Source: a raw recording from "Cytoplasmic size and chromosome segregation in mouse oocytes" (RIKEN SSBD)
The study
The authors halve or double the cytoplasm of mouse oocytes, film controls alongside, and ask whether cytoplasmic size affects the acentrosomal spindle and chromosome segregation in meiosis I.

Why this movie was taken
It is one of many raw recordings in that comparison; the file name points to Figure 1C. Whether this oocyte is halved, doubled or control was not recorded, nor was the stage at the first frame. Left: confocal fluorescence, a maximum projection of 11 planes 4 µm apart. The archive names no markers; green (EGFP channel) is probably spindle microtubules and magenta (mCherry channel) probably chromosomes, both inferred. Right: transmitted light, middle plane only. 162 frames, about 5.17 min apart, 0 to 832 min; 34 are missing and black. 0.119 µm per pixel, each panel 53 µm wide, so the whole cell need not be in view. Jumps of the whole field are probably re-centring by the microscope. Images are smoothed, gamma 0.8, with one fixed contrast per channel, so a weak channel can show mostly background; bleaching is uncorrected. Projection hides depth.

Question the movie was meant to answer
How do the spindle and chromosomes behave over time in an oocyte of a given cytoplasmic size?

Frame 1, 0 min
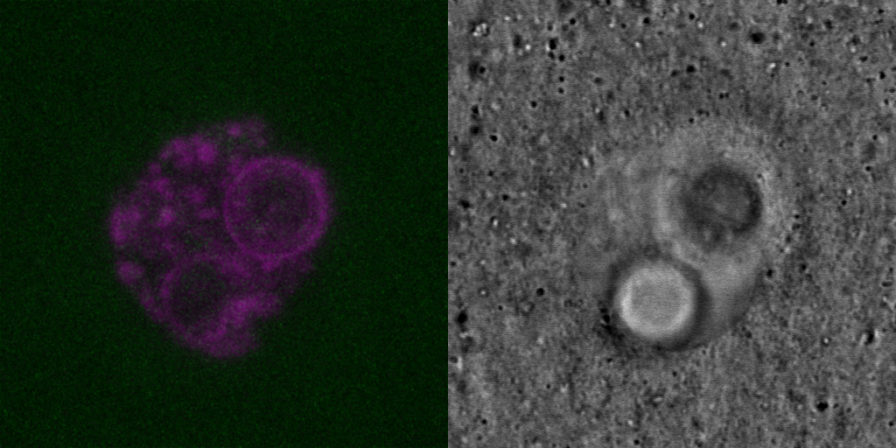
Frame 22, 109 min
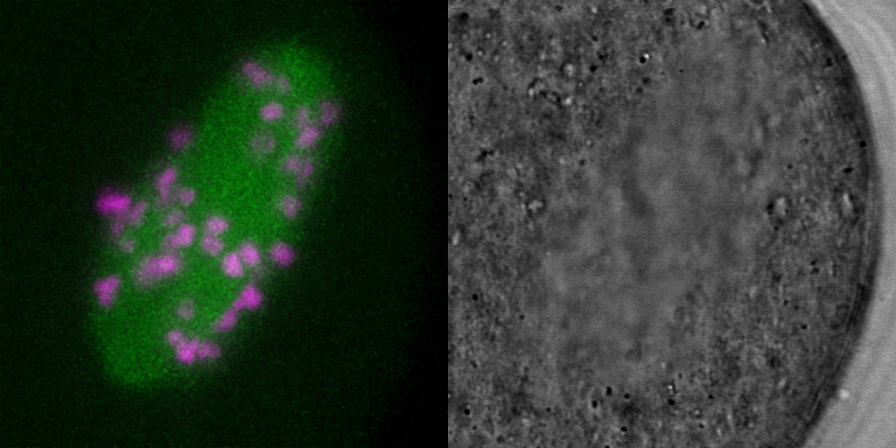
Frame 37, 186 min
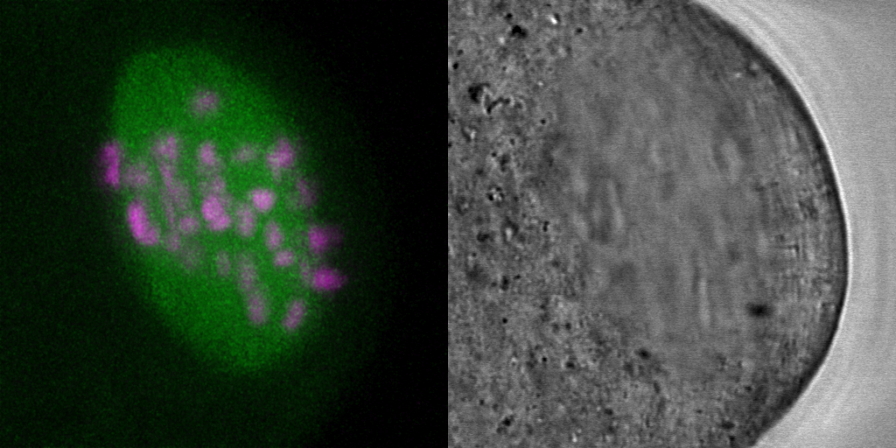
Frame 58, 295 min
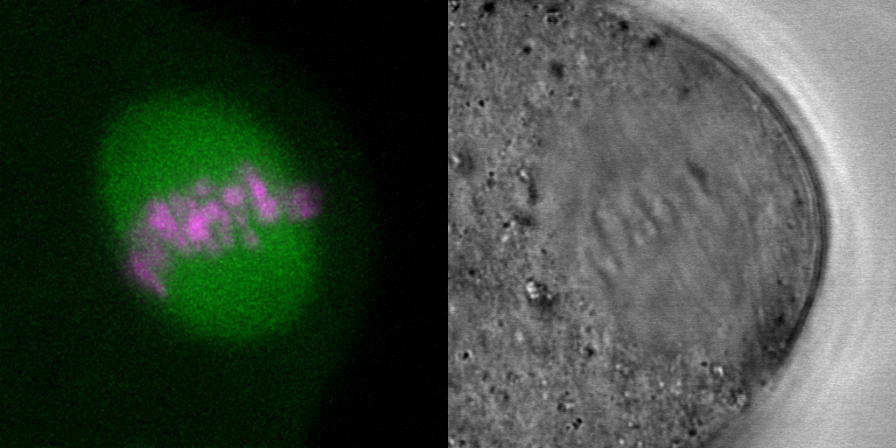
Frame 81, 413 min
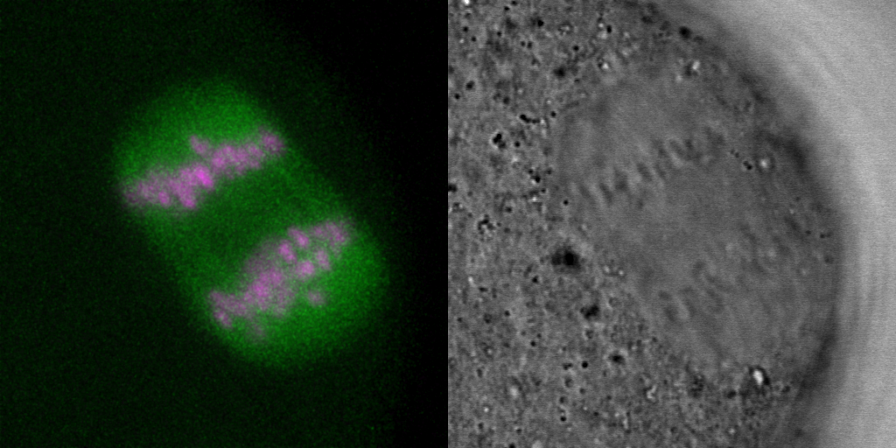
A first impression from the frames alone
Two nuclei build one shared spindle that is wide rather than long. Seen: two adjoining nuclei, each with a large nucleolus, break down between 31 and 41 min. About 35 chromosome bodies then mix on one spindle and one plate. Before anaphase the spindle is about 28 by 23 µm, against widths of 15–19 µm in three other recordings with about 20 bivalents. Inference: chromosome number may set spindle width while another limit holds length. Earlier work on fused mouse blastomeres also links chromosome number to width. If so, this oocyte does not test enlarged cytoplasm alone, because chromosomes are probably doubled with it. The file name does not reveal this.

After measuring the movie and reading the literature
Two nuclei, one spindle, wider just before division
One very large mouse egg cell with two nuclei gathered both sets of chromosomes into one spindle, which just before division was about a third wider, but no longer, than the spindle of one very large egg cell with a single nucleus.

What could not be tested comes first. This is one two-nucleus oocyte against three one-nucleus oocytes, of which one is similarly large. There is no fusion record, no 3D chromosome count and no second two-nucleus cell. Cause is therefore inferred.

What is seen: at 21-31 min two nuclei meet at a notch, each with a large nucleolus. Ten minutes later two chromosome clusters flank one small microtubule focus, and they then share one spindle. Up to 34 chromosome bodies are detected, against 17-21 in the other three movies. Medians give a ratio to L21 of 1.53, not 2, as crowding could cause; about 40 bivalents is likely, not shown.

The reader's late dimensions hold. Half-height size is 26.7 x 21.2 µm, and 28.7 x 22.6 at a looser outline. The one-nucleus spindles are 14.2-16.3 µm wide. L21, the large one-nucleus cell, is 28.3 x 16.3 µm. The ratio is stable across thresholds and the chromosome plate agrees. All images are maximum projections, so a flattened spindle could exaggerate width; depth cannot be checked.

Measurements against a simple reading matter. Matched by stage, the main spindle is 21-22 µm wide throughout, but L21 is 17.8-18.9 µm for much of prometaphase and narrows to 16.0 only near anaphase. The gap is 14-20% at mid-stage and 34% at the end. L21 is also 22-37% wider than the small cells at mid-stage with one nucleus, so large cytoplasm may contribute. The metaphase II plate is only 13% wider than in L16. Cell sizes rest on partial arcs.

'Wide rather than long' describes only the last 20-30% of meiosis I. Earlier this was the longest spindle of the four, 45 µm against 36 in L21. A limit on length is not demonstrated.

Chromatin as the main cause of the late extra width remains the best account (65%), largely because independent work predicts it. PMC13661270 reports plate width following chromatin amount, predicts 35% for doubling and cites pig oocytes at 26%. In PMC6811537, tetraploid acentriolar mouse blastomeres behave similarly, including two spindles becoming one. What is new here is one oocyte's time course.

The source paper could be read only as an abstract, which mentions neither two nuclei nor width; two-nucleus oocytes may be a planned condition. For archive users, this file probably does not test cytoplasmic size alone.

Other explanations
1. Large cytoplasm alone. For: L21 is wider than both small cells at mid-stage (18.5-18.9 against 13.8-15.0 µm at 0.4-0.7), and the main cell may be larger still. Against: late L21 (16.0) is close to small L26 (15.5), and the main spindle stays at 21.4. As the main cause of late width: 15%. As a contributor at mid-stage: likely (60%).
2. Doubled microtubule-organising or other nuclear material rather than chromatin. For: brought in with the second oocyte; not labelled here, so untested. Against: plate width rises with spindle width, which chromatin predicts; but spindle material could widen both. 15%.
3. A stage or behaviour difference: L21 narrows before anaphase and the main spindle does not. For: a check. It explains why the ratio grows from 1.14 to 1.34 but not why the main spindle is wider throughout. Normal variation between oocytes cannot be measured with one cell each. 5-10% as the whole account.
4. Projection or measurement artefact. A maximum projection cannot show depth: a flattened main spindle or a deep, narrow L21 spindle could exaggerate the ratio. Thresholds and the chromosome channel agree. 5% as the whole account.
5. One lobed nucleus with 20 bivalents: two outlines, two clusters and up to 34 bodies speak against it. 3%.

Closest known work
PMC13661270 (opened at passages) is the nearest. Plate width follows chromatin amount (exponent about 1/3); 35% widening predicted on doubling; tetraploid pig oocytes 26% wider with much less effect on length; length tied to microtubule factors and cell size. Same: direction, late size, separation of width from length. Differs: the passages read describe no live fused two-nucleus mouse oocyte and no equal-volume one-nucleus comparator.
PMC6811537 (opened at passages): tetraploid acentriolar mouse blastomeres have wider plates; in binucleated ones two spindles fuse into one. Differs: mitosis in embryos.
PMC12800424 (opened at passages): double-sized diploid and tetraploid mouse embryos, separating size from ploidy in embryos.
PMC7253481 (opened at passages): MI-MII oocyte fusion by the same laboratory, not about spindle width.
PMC4728387 (abstract only): cytoplasm determines spindle size in pig-mouse nuclear exchange.
What is left as new: a time course of one such oocyte, with constant width of about 21 µm and early over-elongation to 45 µm.

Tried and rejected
A plate-based axis was rejected for L21 because the axis flipped (SD 2.4 µm); the spindle long axis was used instead. Total chromosome brightness was not compared because contrast is set per movie. Radius fits to the main cell are unstable near the polar body. The comparison of anaphase widths was not completed: the script stopped after the main movie (19.1-19.6 µm at frames 81-82). Metaphase II could not be compared with L21, whose egg spindle is mostly cut off by the frame edge; L26 metaphase II was viewed but not measured. No paper on fusing two germinal-vesicle mouse oocytes was found. The first version's statement that all windows were the last hour before anaphase was wrong for L16 and is corrected.

